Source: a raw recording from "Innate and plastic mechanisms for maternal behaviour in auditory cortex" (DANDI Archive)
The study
Mouse pups away from the nest emit ultrasonic distress calls, and virgin females can learn to retrieve them while co-housed with a mother and litter. The authors imaged calcium in excitatory or inhibitory neurons of female auditory cortex during pure tones, pup calls and tempo-morphed calls, to ask how much sensitivity to calls is innate and how experience and oxytocin shape it.

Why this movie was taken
It is one of many recordings in that collection, not chosen for what it shows. It is in vivo two-photon imaging of the left auditory cortex of a pup-experienced (co-housed) C57BL/6 virgin female. The grey signal is a calcium indicator (type not recorded) in inhibitory neurons; a cell brightens as calcium rises with firing. Calls with changed inter-syllable intervals were played; the session name suggests call 71b, listed as a prototype, but sound times are not stored. One panel, 230 frames, about 0.26 s apart, 0 to 58.62 s, cut from raw frames 609-842 of 2020. A 5-frame (1.3 s) running mean and 1.1 px smoothing blur fast changes. Contrast is fixed; motion and bleaching are uncorrected; grain is photon noise. Scale unknown; the picture may be rotated or mirrored.

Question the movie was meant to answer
Do inhibitory neurons in an experienced female change their calcium signal while tempo-morphed calls are played, and if so, which cells and when?

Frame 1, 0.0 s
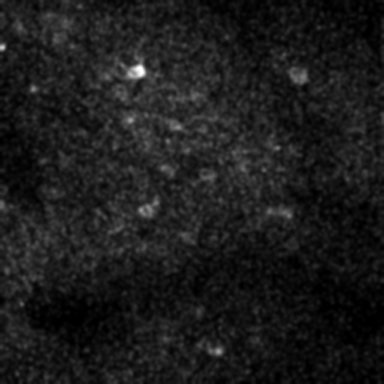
The cells here are inhibitory neurons of the auditory cortex, a sparse minority among excitatory neurons that carry no label. As known from other work, they release GABA onto pyramidal cells and onto each other, setting the gain and timing of sound responses. Parvalbumin cells act fast on the soma, somatostatin cells act on dendrites and VIP cells often inhibit other interneurons; this label does not separate them. Firing opens voltage-gated calcium channels, and the indicator brightens over tenths of a second, then decays more slowly as calcium is pumped out. The experiment asks whether changing the gaps between call syllables alters this inhibition in a female that has lived with pups.

At this moment most of the population sits at low calcium, with perhaps a dozen somata barely rising above a dim haze, probably from out-of-focus processes. One neuron is far brighter, with short stubs of probable dendrites leaving its soma; it may be firing, or simply hold more indicator or resting calcium, which one frame cannot settle. Several dimmer cells appear as rings, as expected when indicator fills cytoplasm but is excluded from the nucleus, so they look healthy. The dark, cell-poor zones are probably shadows of overlying blood vessels.

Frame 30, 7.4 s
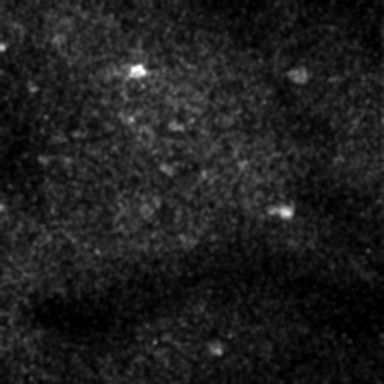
One inhibitory neuron, beside the cell-poor zone on the flank opposite the brightest cell, is loading with calcium while most of its neighbours end near or below their starting level. It is faint until about 2.6 s, climbs to a first peak near 5.3 s, slackens, and is brightest at about 7.4 s. The signal spans a rounded soma and a short extension, probably a proximal dendrite, though an adjoining second cell is possible. A single brief burst should peak within tenths of a second, so a rise over roughly four seconds suggests repeated firing, each bout adding calcium before the last is cleared. Depth movement competes for the start: near 3.8 s a central neuron, the round cell near the vessel shadow and the lone cell beyond the cell-poor zone brighten together for about a second, but they fall back while this neuron keeps climbing. Without sound times, a call response cannot be told from spontaneous activity.

The brightest neuron stays bright until the end, which fits high indicator or resting calcium, or sustained firing, better than one transient. A ring-shaped cell nearer the centre ends dimmer, perhaps firing less, but its change is close to the noise.

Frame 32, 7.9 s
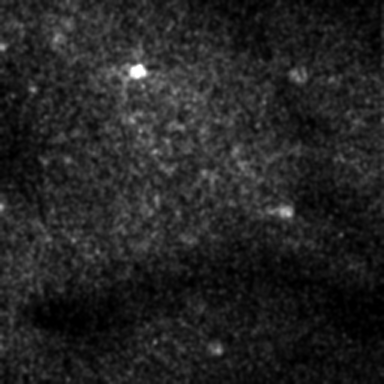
A shared calcium rise is starting across the inhibitory network. Within about half a second the haze, largely unresolved dendrites and axons of the labelled cells, climbs to almost a third above its level at 7.2 s. The brightest neuron's soma gains about as much and fills to the top of the display range, and a thin process beneath it, probably a dendrite, stands out more. The round cell near the vessel shadow and the lone cell beyond the cell-poor zone hardly change, so brighter illumination does not explain it, and the somata have not moved sideways. Synchronous input, such as a call or arousal, would do this; without sound times the cause is unproven, and time averaging blurs the onset by about half a second. A small depth shift could contribute.

The neuron that had been loading calcium moves the other way, dimming slightly from its 7.4 s peak in soma and extension. Its firing has probably slowed, so pumps and exchangers now remove calcium faster than spikes admit it. It is therefore probably driven separately from the brightest neuron, so high indicator or resting calcium alone no longer explains the latter well.

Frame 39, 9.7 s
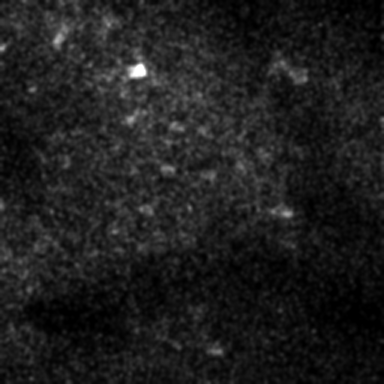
The inhibitory network's shared calcium rise peaks and passes, and the tissue then shifts relative to the imaging plane. The haze of inhibitory processes peaks near 8.4 s, about half above its level at 7.2 s, and is nearly back by 9.7 s. The brightest neuron peaks with it, also about half above its earlier level, and clears more slowly; a neuron at the field's edge rises and falls in step. Two seconds of rise and fall, without sideways movement, fit a brief synchronous burst of firing and synaptic drive, possibly a call response, better than focus alone.

By 9.2 s, as the haze subsides, several cells far apart also change shape together: the ring-shaped soma near the vessel shadow loses its ring and gains an irregular neighbour, the lone cell beyond the cell-poor zone flattens, and several central somata stand out. Calcium entry would not reshape an outline, so brain movement, perhaps from breathing or a body movement following the burst, probably contributes here.

The neuron that had been loading calcium keeps dimming from before this shift, consistent with clearance, but its later flattened form makes its calcium level unreliable.

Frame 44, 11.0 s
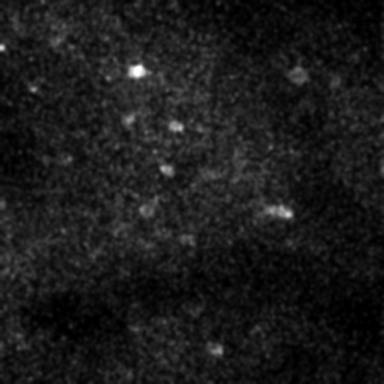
The tissue is probably settling back toward its earlier imaging plane, so the same inhibitory neurons are again being sampled through their middles. The soma near the vessel shadow regains its round, ring-like outline as its irregular neighbour fades away, and the lone cell beyond the cell-poor zone becomes rounder. An elongated cell on the far side of the brightest neuron fades meanwhile. Such mixed gains and losses fit a reversing displacement better than a shared sound response. The averaging window spans this whole interval, so the real return may have been quicker than it looks.

The neuron that had loaded calcium brightens again in both soma and extension. It probably still holds some of that calcium, and part of its recent dimming was loss of focus rather than clearance, though renewed firing is possible. Two central somata also become brighter and more compact, mainly after 10.2 s; firing could contribute, but refocusing alone could explain them. The brightest neuron falls steadily, losing most of the gain it made near 8.4 s, and the haze returns to its level before the rise, so calcium from that shared burst is being cleared.

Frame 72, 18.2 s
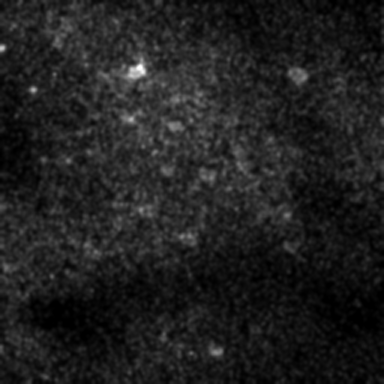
The inhibitory neuron that had loaded calcium beside the cell-poor zone has now cleared most of it. Its soma and extension fall steeply by 13.3 s, then fade slowly until only a faint patch remains at 18.2 s. The round cell near the vessel shadow and the lone cell beyond the cell-poor zone keep roughly their brightness, so field-wide bleaching is unlikely. Firing has probably dropped and extrusion now dominates, although a local focus change could add to the loss.

Two central neurons also end dimmer, but not together. The one nearer the brightest cell dips at 12.3 s, recovers to a peak near 14.6 s, then weakens again, which could be a second firing bout or movement through focus. The other mostly declines, while a cell beside it emerges from about 13.3 s and is clearest near 15.9 s. These staggered changes share no single drive. From about 17.4 s, however, the haze and the brightest neuron begin to climb together again, roughly ten seconds after their joint rise at 7.4 s, so a second, weaker shared input may be starting. The brightest neuron's outline also becomes irregular with a short upward process, so residual tissue movement still limits these readings.

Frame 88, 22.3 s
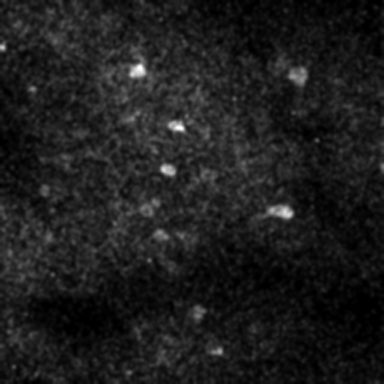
The inhibitory network finishes a second, weaker shared calcium rise and is then resampled by a slow shift in depth, with renewed firing probably added in a few cells. The haze peaks near 18.9 s, about a quarter above its earlier level, then declines slowly; the brightest neuron peaks near 18.4 s. The central neuron nearer the brightest cell climbs from 18.9 s, close to that rise, so the same input may have recruited it. The one beyond it climbs more gradually, and the neuron beside the cell-poor zone, faint until 19.5 s, regains signal from 20.2 s and is bright in soma and extension by 22.3 s; both are too late to follow it directly.

Other changes are hard to explain by calcium alone: a thin process, probably a dendrite, is clearest at 20.2 s and then fades, a soma emerges in the cell-poor zone from 21.0 s, and the round cell near the vessel shadow regains an irregular neighbour while the haze thins. This resembles the shifted view at 9.7 s, so the tissue has probably moved back toward that depth. The earlier neuron's steep fall before 18.2 s may therefore have been partly defocus, and I gave clearance too much weight. Without sound times, a call response stays unproven.

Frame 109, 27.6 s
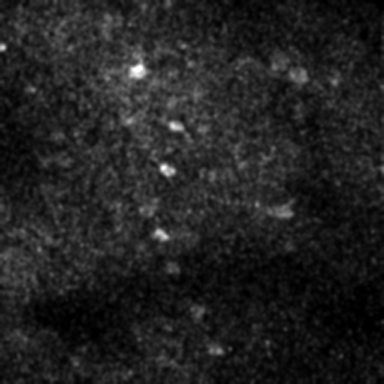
Three central inhibitory neurons probably end this interval with a renewed calcium rise, while the neuron beside the cell-poor zone loses its signal. That neuron stays bright through 24.1 s, then falls over about two seconds, consistent with firing stopping and calcium being pumped out. The central neuron nearer the brightest cell fades earlier, mostly by 24.1 s, and the one beyond it later, so these declines are not one shared event.

By 27.6 s both central neurons have brightened again. A third, at the near edge of the cell-poor zone, is lost at 25.1-25.9 s, reappears at 26.6 s and is now clearly brighter than at 22.3 s. This near-coincident rise could reflect common input, including sound. The brightest neuron and the haze have also begun to climb, about ten seconds after their last joint rise. Depth movement competes: the round cell near the vessel shadow dims as its irregular neighbour returns, the faded neuron's outline changes, and thin processes appear, including a beaded, probable neurite near it. Without sound times, a call response remains unproven.

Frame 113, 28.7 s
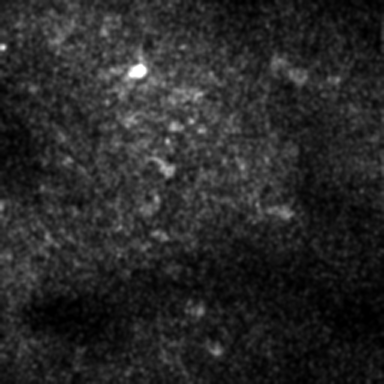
A third shared calcium rise spreads through the inhibitory network, about ten seconds after the second. From 27.6 to 28.7 s the haze of inhibitory processes gains about a quarter across the tissue, and the brightest neuron's soma climbs by a similar amount and reaches the display ceiling as its upward dendrite sharpens. Small puncta, perhaps neurites cut in cross-section, emerge around the neuron nearest the brightest cell, and a beaded string forms beside the brightest neuron. Calcium entering many neurites at once explains these together, with the somata still in place; a synchronous input, perhaps a call, is the simplest cause.

The three central neurons do not join in; all three fade progressively, partly veiled by the brighter haze. As the middle one's soma dims, a curved process, probably its proximal dendrite, becomes clearer from 27.9 s and joins the soma by 28.7 s. Calcium clearance alone should dim a soma and its dendrite, not reveal one as the other fades, so a small depth shift probably adds to the picture. Inhibition of these cells by their neighbours could also lower their calcium, but nothing here separates that from defocus.

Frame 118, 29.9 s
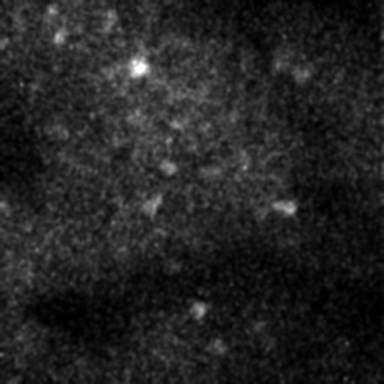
The shared calcium rise peaks in the inhibitory network and starts to clear, just as the tissue moves sideways and through the imaging plane. The haze is highest near 29.0-29.2 s, about half above its level in the quiet seconds before, and then falls. The brightest neuron peaks with it, holds until 29.7 s, then shrinks to a ragged bright core and loses its upward process, as clearance and defocus together would produce. Displacement starts only near 29.4 s and carries widely separated somata the same way by roughly a fifth of a soma's width, so it cannot have caused the rise; a body movement triggered by the same stimulus is possible.

The middle central neuron loses its curved, probable dendrite by about 29.4 s while its soma persists as a rounder body. Beneath it, the arc-shaped profile fills into a wedge-shaped soma, the puncta around its neighbour fade, and two or three compact profiles emerge beyond the brightest cell. The neuron beside the cell-poor zone brightens gradually in soma and extension. Renewed firing is possible, but its return alongside these shape changes means I gave calcium clearance too much weight in its loss by 26 s.

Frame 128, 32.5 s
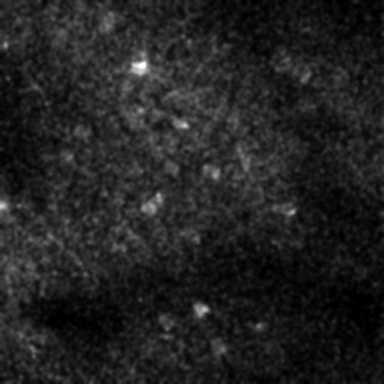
The tissue is still moving through depth, so the interval mostly shows different slices of the inhibitory neurons, with a small shared brightening on top. The haze, down by 30.7 s, rises again by about a fifth near 31.7 s and the brightest neuron with it; a weaker echo of network activity fits, but the moving plane makes this uncertain. The wedge-shaped soma becomes round, bright and partly ring-like by 30.5-30.7 s, as if cut through its nucleus, then turns two-lobed from 31.7 s. Calcium entry might add brightness, but would not reshape a soma twice.

The middle central soma fades to a faint ring while a neighbour toward the cell-poor zone grows from a dim smear into a clear body, and fine neurites appear at a distance. The soma inside the cell-poor zone dips and is bright again by 32.3 s, and around 31.7 s small new profiles appear near it, while the lone cell beyond stays dim. The brightest neuron regains its upward process from 31.2 s, supporting the earlier defocus reading.

The neuron beside the cell-poor zone holds until 30.7 s, then fades and thins by 32.5 s. Calcium clearance may contribute, but its changing outline and the missing sound times leave a call response unproven.

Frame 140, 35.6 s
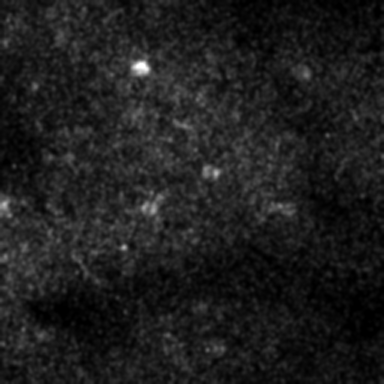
The inhibitory neurons are still being cut at changing depths, but one is a modest candidate for real firing. The central neuron toward the cell-poor zone brightens from 33.5 s, stays high to about 35.1 s, then weakens. Calcium entry followed by clearance would fit, but its signal also resolves into two lobes around a dimmer centre, as expected if the plane now crosses its nucleus.

Other cells point to movement. The central soma nearest the brightest cell fades by 33.5 s, and a thin oblique process, probably a dendrite, is left there by 35.1 s. The bright soma inside the cell-poor zone is mostly lost between 33.0 and 34.6 s, while the lone cell beyond it only dims. Calcium clearance could produce that fall, but the joint loss favours defocus. A straight neurite, clear at 33.0 s, also fades. A neuron at the field's edge brightens to 33.3-33.8 s and then weakens, but it sits where sideways movement brings it in and out of view.

The brightest neuron becomes a fuller dome and loses its upward process, while the neuron beside the cell-poor zone broadens without a clear transient. The haze declines throughout, so no shared call response is evident.

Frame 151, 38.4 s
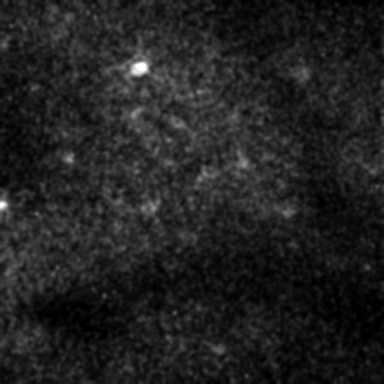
The inhibitory neurons are still shifting through the imaging plane, and the plane probably now lies nearer the edges of several somata, where their dendrites emerge. Of the two central neurons that began two-lobed, the one nearer the brightest cell dims by 36.6 s and is replaced by an irregular, branching profile. The other rounds into a cup or ring before fading to a patch. Clearance of calcium could dim both, but would not remodel their outlines, so I now think my firing candidate at 33.5-35.1 s is weaker.

The oblique process nearest the brightest cell thickens into a compact body by about 37 s, then turns broad and dim, so it may have been a grazing cut through a soma. Fine processes, probably dendrites, reappear around the brightest neuron from 37.4 s.

A neuron at the field's edge becomes compact and much brighter, clearly by 37.4 s; calcium entry is possible, but better centring fits too. From about 38.1 s the haze and the brightest neuron begin to climb together, and a compact cell near the edge neuron strengthens. This comes about ten seconds after the last shared rise, so another synchronous input may be arriving.

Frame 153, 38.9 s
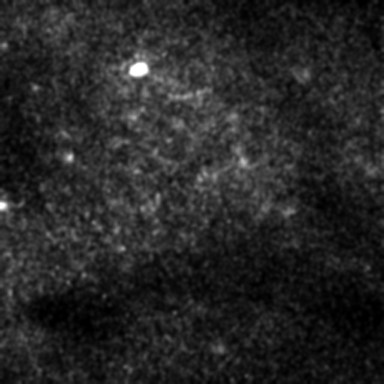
A fourth shared calcium rise is under way in the inhibitory network. In half a second the haze gains about a fifth, the brightest neuron's soma gains nearly a quarter and fills to the display ceiling, and a compact cell near the edge neuron brightens sharply without changing place. A beaded process near the brightest neuron, barely visible at 38.4 s, becomes a continuous string by 38.7-38.9 s, in the same place as the string seen with the rise near 29 s. In other studies, many cortical interneurons have beaded, sparsely spiny dendrites, and their axons carry varicosities, so either type of process could look like this. Calcium entering these neurites would make them stand out as the somata that drive or share them become active.

The tissue is also drifting back sideways toward its earlier position, so refocusing probably adds to the sharpening. A thin strand appears between the branching central profile and the fading patch toward the cell-poor zone; it probably belongs to one of the two cells, and its meeting the other does not show a synapse. An oblique central profile blurs away. A call response is possible, but the sound times are missing.

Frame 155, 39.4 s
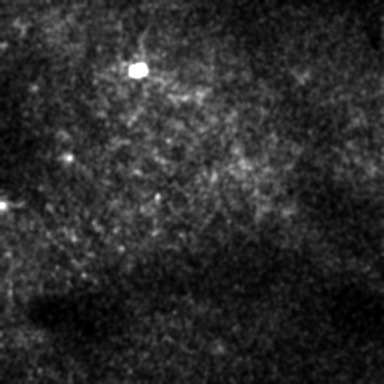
The inhibitory network's calcium is still rising together, and its processes are lighting up around the somata. The haze gains more than a tenth in half a second, the compact cell near the edge neuron brightens by almost a third, and the edge neuron gains a little before it too nears the display ceiling. The brightest neuron's upward process, probably a dendrite, reappears faintly at 39.2 s and by 39.4 s runs well beyond its enlarged, saturated soma. The beaded string beside it thickens and breaks into clumps, most clearly at its far end. Spikes and synaptic drive spreading calcium into dendrites and axons fit this better than a depth change alone, which would not brighten the haze across the tissue.

Movement still contributes, since the tissue is sliding back sideways. The thin strand between the central profiles is already lost at 39.2 s, before its link to either cell could be traced, so my assigning it to one of them remains a guess. The central profile toward the cell-poor zone spreads into haze, while a small punctum nearby sharpens, perhaps a neurite cut across. A call could be the common drive, but nothing here times a sound.

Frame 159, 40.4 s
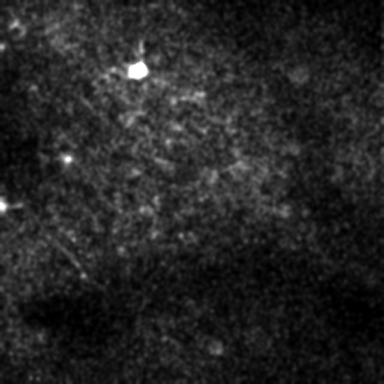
The shared calcium rise reaches its crest in the inhibitory network and begins to clear. The haze peaks near 39.7 s, about half above its level at 37.9 s, and has lost nearly half of that gain by 40.4 s. The brightest neuron, its upward dendrite and its beaded string peak at 39.7-40.2 s and then weaken, and the compact cell near the edge neuron, more than twice its brightness at 37.9 s, also turns over. The haze falls first and the somata later, as expected if thin processes with more surface for their volume extrude calcium faster. The edge neuron sits at the display ceiling, so its own peak is partly hidden.

The tissue has now returned sideways close to its earlier position, so movement still mixes with activity. A straight neurite between the edge neuron and the cell-poor zone sharpens by 39.7 s and stays continuous to 40.4 s; whether it is axon or dendrite is unclear. A soma at the corner beyond the brightest neuron becomes ring-like, as if now cut through its nucleus. The round cell near the vessel shadow and most central somata show no matching rise, so the input recruits only some cells.

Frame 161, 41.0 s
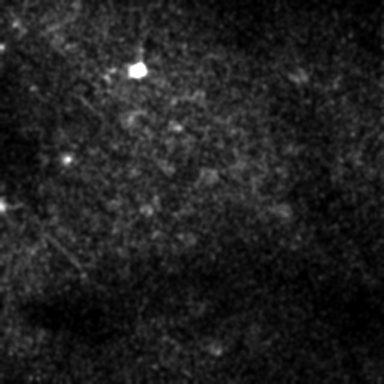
Calcium from the shared rise is being cleared through the inhibitory network. The haze falls by about a sixth between 40.4 and 41.0 s, the beaded string and the brightest neuron's dendrite dim, the compact cell near the edge neuron declines more slowly, and the edge neuron weakens along with its short process. The brightest soma shrinks a little but is still saturated, so it holds calcium longer than the thin processes.

As the bright haze lifts, somata replace fine processes among the central cells. One central patch broadens by 40.7 s into an angular body, as if the plane were entering a soma, while the branching process beside it, toward the cell-poor zone, fades. A small central body nearer the brightest neuron becomes more compact and brighter against the general decline; it may be starting to fire, but a slice through its edge explains the change equally well. The corner soma loses its ring, the round cell near the vessel shadow becomes irregular, and a short oblique neurite sharpens, so some depth movement continues.

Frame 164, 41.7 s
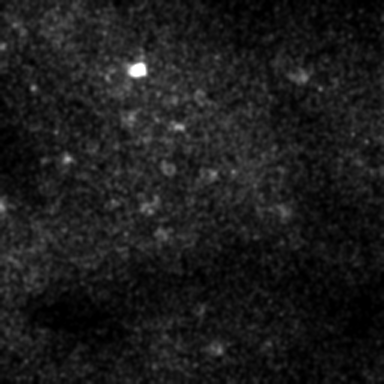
The shared calcium rise is nearly over in the inhibitory network, and somata again dominate the view. By 41.7 s the haze is back to its resting level, about two seconds after its peak. The compact cell near the edge neuron has lost close to half its signal in 0.7 s and the edge neuron still more, while the brightest neuron declines slowly from saturation. Both straight neurites, one near the brightest neuron and one by the cell-poor zone, are nearly lost by 41.5 s, and the upward dendrite shortens. Their fading in step with the haze fits calcium clearance.

Some changes still need movement. A smudged central profile, wedge-like at 41.2 s, becomes a small ring with a dark centre by 41.5 s, as expected if the plane now crosses its cytoplasm around an indicator-free nucleus. Calcium entry could brighten that cell but would not hollow out its profile. An arc-shaped central profile collapses to a compact patch, and the angular body noted at 41.0 s shrinks toward one side, so the plane probably only grazed it rather than entering a soma.

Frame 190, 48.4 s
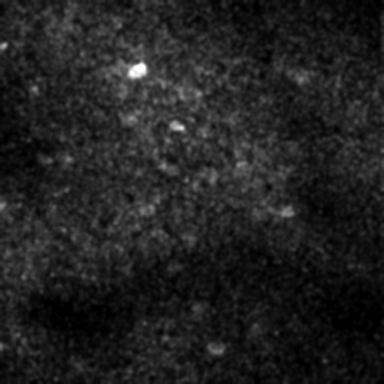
One small central inhibitory neuron, the compact body nearest the brightest cell, is probably firing in two bouts. It is bright by 42.7 s, weakens by 45.1 s, rises again by 46.1-47.4 s and falls by 48.4 s. Its position and outline change little, so calcium entry and clearance explain this better than most earlier changes, though small depth shifts could still modulate so small a profile. Both bouts come while the haze is flat, so they do not follow the shared rises directly.

The first rise has company: the small ring-shaped soma fills in, and a third cell at the edge of the cell-poor zone brightens, then is lost by 45.1 s. Common input is possible, but the second rise is largely confined to the first neuron. The brightest neuron meanwhile keeps clearing calcium and is near its resting level by about 46 s.

From 48.1 s the haze among the central cells climbs again, about ten seconds after the last onset, and the beaded string beside the brightest neuron reappears, while the bursting neuron and its neighbours fall. This looks like a fifth shared input beginning. The lone cell beyond the cell-poor zone keeps its brightness but becomes cup-shaped, so depth is still drifting. Without sound times, no call can be named as the cause.

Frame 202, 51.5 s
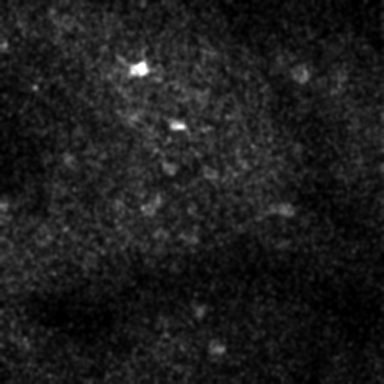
A fifth shared calcium rise passes through the inhibitory network, while the small central neuron nearest the brightest cell does the opposite. The haze peaks near 49.1 s, about a third above its resting level, and is half gone by 49.9 s. The edge neuron flashes from faint to bright and back by about 50.7 s, and the brightest neuron climbs and stays high to 50.4 s; its beaded string is strong and then fades. Somata barely move sideways during the rise, so synchronous firing and synaptic drive fit best, possibly from a call.

The small central neuron fades into the haze by 49.4 s, is faintly visible again at 50.4 s, and is bright and compact by 50.9-51.5 s. Inhibition from neighbours, or a pause between its own bouts, could empty it of calcium just as the network is active. But two other central cells and the soma in the cell-poor zone weaken with it, and the brightest neuron shows two diverging processes by 50.9 s, the lone cell loses its cup shape, and the neuron beside the cell-poor zone shows a long, thin probable neurite by 51.5 s. A brief depth shift accompanying the response could therefore explain its absence.

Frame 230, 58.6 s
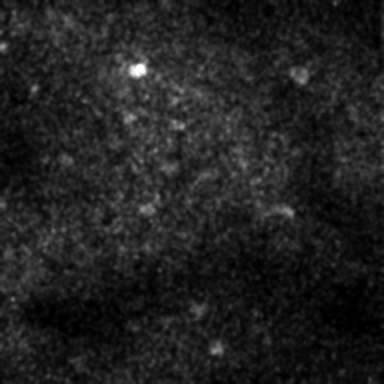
The small central inhibitory neuron nearest the brightest cell loses most of its signal, partly regains it, then fades again, probably because tissue movement keeps carrying it through the imaging plane. It dims sharply by 52.7 s, is faint at 53.8 s, peaks more weakly at 56.3 s, tapers to one side by 57.3 s and is dim at 58.6 s. The first fall alone would fit calcium clearance after firing, and the 56.3 s peak a smaller bout.

However, the two central somata farther from the brightest cell also fade by 53.8 s and return by 55.0-56.3 s, as one of the brightest neuron's probable dendrites disappears and reappears. That neuron ends as a rounded soma without clear processes, and the neuron beside the cell-poor zone loses its long neurite and becomes an arc. Common input could add to the joint return, but would not explain these outlines. The lone cell beyond the cell-poor zone persists, arguing against general bleaching. In the last quarter second the haze and the brightest neuron climb together once more, about ten seconds after the rise at 48.1 s, so the movie ends as a sixth shared input seems to begin. Its regular spacing suggests an external trigger such as calls, but no sound times confirm it.

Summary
Inhibitory neurons of the auditory cortex release GABA onto pyramidal cells and each other, shaping the strength and timing of sound responses. Their spikes admit calcium, which the indicator reports before pumps clear it. The main event is a shared calcium rise that recurs about every ten seconds, starting near 7.4, 17.4, 27.5, 38.1, 48.1 and 58.4 s. Each time the haze of inhibitory dendrites and axons brightens within about a second, by a quarter to a half in the five complete rises, and is mostly back two seconds after its peak (the second decays more slowly). The brightest neuron rises with it, as do an edge neuron and, most strongly at 38-41 s, a compact cell; beaded neurites reappear in the same places. Other neurons change between these rises: the one beside the cell-poor zone at 2.6-7.4 s, and a small central one at 42.7 and 46.1-47.4 s. The brain also moves through the imaging plane, clearly so at 29.4-40 s, when somata shift sideways and change outline.

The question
The movie answers this in part. Yes, inhibitory signal changes repeatedly: the neuropil, the brightest neuron and the edge neuron rise together at regular intervals, while the round cell near the vessel shadow, the lone cell and most central neurons do not clearly join. The spacing matches a 40-frame cycle, and similar rises fall at the same point of that cycle in two other recordings from this mouse and in one from another co-housed female, but not clearly in two further animals. That regularity suggests a repeated trial, probably each call. Sound times are not stored, so this is an inference, and neither call type nor tempo can be tested. Saturation hides the size of the largest responses, and averaging blurs onset by about half a second.

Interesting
1. The shared rise could be call-evoked drive to inhibitory dendrites, axons and a few somata. Confidence that it recurs on a fixed cycle is high; that sound drives it, moderate. Sounds also evoke small stereotyped movements, which explain sound-evoked activity in mouse visual cortex (PMC9905016) and accompany it in auditory cortex (PMC13326863). Sound times, face video and silent trials would separate hearing from movement.

2. The small central neuron falls from bright to nearly absent during the 48.1 s rise and returns by 51 s. It might be inhibited by its active neighbours. Confidence is low, because nearby cells weaken too, as a brief depth shift predicts. Imaging several planes with a calcium-insensitive red marker would test it.

3. The neuron beside the cell-poor zone brightens over seconds before the first shared rise, in soma and extension. This could be sustained firing of a slowly recruited interneuron type. Confidence is low to moderate, since the cell later varies with depth. The same red marker, then staining to identify its type, would help.

